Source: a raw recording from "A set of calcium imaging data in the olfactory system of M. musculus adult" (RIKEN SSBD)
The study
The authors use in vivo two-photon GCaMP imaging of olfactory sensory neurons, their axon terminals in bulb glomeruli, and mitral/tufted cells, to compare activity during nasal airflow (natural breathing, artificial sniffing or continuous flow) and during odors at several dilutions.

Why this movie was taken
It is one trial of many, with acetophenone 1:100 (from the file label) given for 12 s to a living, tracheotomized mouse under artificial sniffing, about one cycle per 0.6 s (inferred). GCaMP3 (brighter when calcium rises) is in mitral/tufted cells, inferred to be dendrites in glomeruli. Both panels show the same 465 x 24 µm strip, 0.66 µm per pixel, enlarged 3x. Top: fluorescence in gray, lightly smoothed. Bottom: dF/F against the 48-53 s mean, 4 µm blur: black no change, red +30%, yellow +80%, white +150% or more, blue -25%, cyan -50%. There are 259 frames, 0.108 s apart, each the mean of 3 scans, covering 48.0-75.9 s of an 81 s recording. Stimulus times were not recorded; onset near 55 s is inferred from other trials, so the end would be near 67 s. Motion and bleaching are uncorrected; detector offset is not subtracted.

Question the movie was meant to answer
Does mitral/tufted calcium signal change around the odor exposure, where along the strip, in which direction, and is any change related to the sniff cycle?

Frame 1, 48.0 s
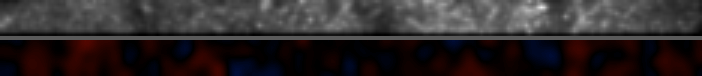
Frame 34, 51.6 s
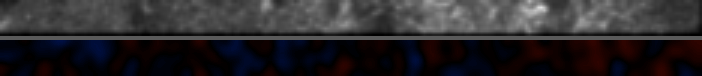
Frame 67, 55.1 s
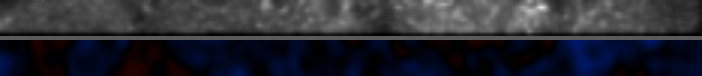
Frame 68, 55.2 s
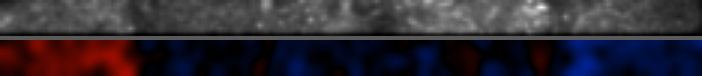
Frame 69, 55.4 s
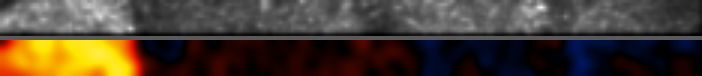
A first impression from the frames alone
The late phase of the odor rhythm matches the odor-free airflow phase, as if two sniff-locked drives arrive a half cycle apart. From the noted peak times, taking a 0.60 s cycle: the bright domain's odor-free highs before odor (49.3-54.6 s) and after it (70.8-75.6 s) fall at nearly the same point of the cycle, although suppression lies between. The middle tufts' highs during odor (60.6, 61.2, 61.8, 64.2 s) fall at that same point, while the first and last domains peak about 0.25-0.35 s away. Inference: the weak late pulses during odor may be a persisting airflow-driven component rather than delayed odor input, while the early pulses carry the odor drive. Known: sensory axons and mitral/tufted cells can follow airflow without odor. Alternatively, inhibition recruited by early glomeruli could carve the late phase, but that would not explain the match with the odor-free rhythm.

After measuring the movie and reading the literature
Odor's late rhythm only loosely matches airflow rhythm
In a strip of the mouse smell center, some patches pulse about half a sniff later than others during odor, as one patch also does in plain air, but the timing match is only approximate and the odor itself can drive these late pulses, so they cannot be read as leftover airflow responses.

Limits first. The tests that would decide, odor under constant airflow and sniffing with no odor, were not available, and all four movies are repeats of one odor in one field. What drives the late pulses is therefore untested.

The reader proposed that weak late pulses during odor are a surviving airflow rhythm and that early pulses carry the odor, because the late pulses share the phase of the plain-air rhythm.

The rhythms are real. One sniff clock of 0.600 s fits all four trials. The bright domain C pulses in plain air by 4.4-6.9%, above noise in 4 of 4. During odor the first and last domains (A, D) peak at 0.00-0.07 of the cycle, the middle domain B at 0.46 and C at 0.37, with trial scatter of 0.01-0.04. Motion is too small to produce this in the two trials tested, and averaging three scans cannot create opposite phases.

The match is loose. In the raw signal C peaks at 0.56 before odor, 0.37 during and 0.48 after; in 4 of 4 trials odor is earlier than both. Scattered light from A and D probably exaggerates this. Full subtraction of neighboring gaps brings C within 0-0.04 of its after-odor phase, which favors the reader, but leaves it 0.07-0.12 before the pre-odor phase in 4 of 4. The correct weight is unknown.

Two results oppose the division into early odor and late airflow. In the first odor sniff B and C rise above twice baseline at phase 0.38-0.49, 4 of 4, so odor can drive the late phase. And A already pulses in plain air before odor at 0.14-0.19, 4 of 4, about 0.4 cycle from C: both phases exist without odor. Domain B fails the noise test before odor in 3 of 4, though it pulses late after odor in 4 of 4, which weakens the case against persistence there. The large onset pulses fade after about two sniffs and do not show what drives the later weak ones.

I prefer domain-specific timing of input, with odor weakening and probably advancing the rhythm in C (0.55). Persistence of an airflow rhythm in C remains open (about 0.3-0.35), and inhibition may contribute.

The record names no paper. It probably belongs to Iwata and colleagues, Neuron 2017, which I could not open. A citing paper I opened says airflow gives glomerulus-specific oscillations and odors shift their phase; others report separate respiration and sensory phases and varied input latency. The finding is ordinary for this field, and the proposed split is not supported.

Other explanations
1. A weakened airflow rhythm persists in C. For: corrected odor phase within 0-0.04 of after odor, 4 of 4. Against: still 0.07-0.12 before the pre-odor phase, 4 of 4, and C can be driven late by odor at onset. About 0.35 for C; about 0.1 that persistence explains both B and C. It can coexist with the preferred explanation.

2. Inhibition from early A and D carving the late phase. For: B and C fall as A and D peak; C mean drops to 0.83-0.91 of baseline, 4 of 4. Against as sole cause: C is late before odor, and B and C are late in the first odor sniff. About 0.25 as a main cause of the steady phase; not testable here.

3. Scattered light from A and D: wrong phase (about 0.05) to make late pulses, but it biases C phase and amplitude. Rejected as source, kept as bias.

4. Motion or processing artefact: shift at most 0.08 µm in 2 trials tested. Each frame averages 3 scans (0.108 s, 0.18 cycle), which lowers amplitude equally for all domains but cannot create opposite phases. Under 0.03.

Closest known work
Nearest opened: PMC12506969, citing Iwata 2017 for airflow-driven, glomerulus-specific oscillation and odor phase shifts. Same: odor-free rhythm in C whose phase moves with odor. Different: its own experiments are airflow discrimination and interneuron imaging. Left as new: only whether one suppressed domain keeps its airflow phase during odor, which is unproven.

PMC5179112 (opened): respiration-driven M/T firing without odor; sensory-evoked activity falls outside that phase. Same: separate phases for the two drives. Different: optogenetic input, single units.

PMC7378796 (opened): sniff-locking of sensory axons, mitral and tufted cells, with different phases. Different: cell-type comparison, no persistence test.

PMC6597857 (opened): varied inhalation-linked latencies of M/T cells under artificial inhalation; some respond to or are suppressed by clean air. Different: 0.25 Hz, single cells.

PMC8059884 (opened): inhalation-linked glutamate latency varies by glomerulus, and suppression of M/T calcium nearly always accompanies reduced glutamate. Favors input timing over lateral inhibition. Different: glutamate imaging.

Iwata 2017 (no PMC text found, not opened).

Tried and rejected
Not possible: constant flow with odor, and sniffing without odor. Trial 29 was requested and is not in the list. The first registration script failed and was rerun on two trials.

A clock fitted per trial and the pooled clock gave the same raw result. A clock error could make before and after coincide (0.38% rate error, outside the fitted interval) but leaves raw C early during odor. I do not claim the before-to-after change as biology.

Gap subtraction was tried with two gap choices and two weights; the gaps may hold real tissue signal and edges of bright domains, so the true weight is unknown.

My earlier wording that B had little airflow rhythm to persist was too strong: B pulses late after odor in 4 of 4. The earlier statement that A pulses in plain air in three printed trials is replaced by 4 of 4. D has no odor-free rhythm above noise before or after odor (0 of 4 each).

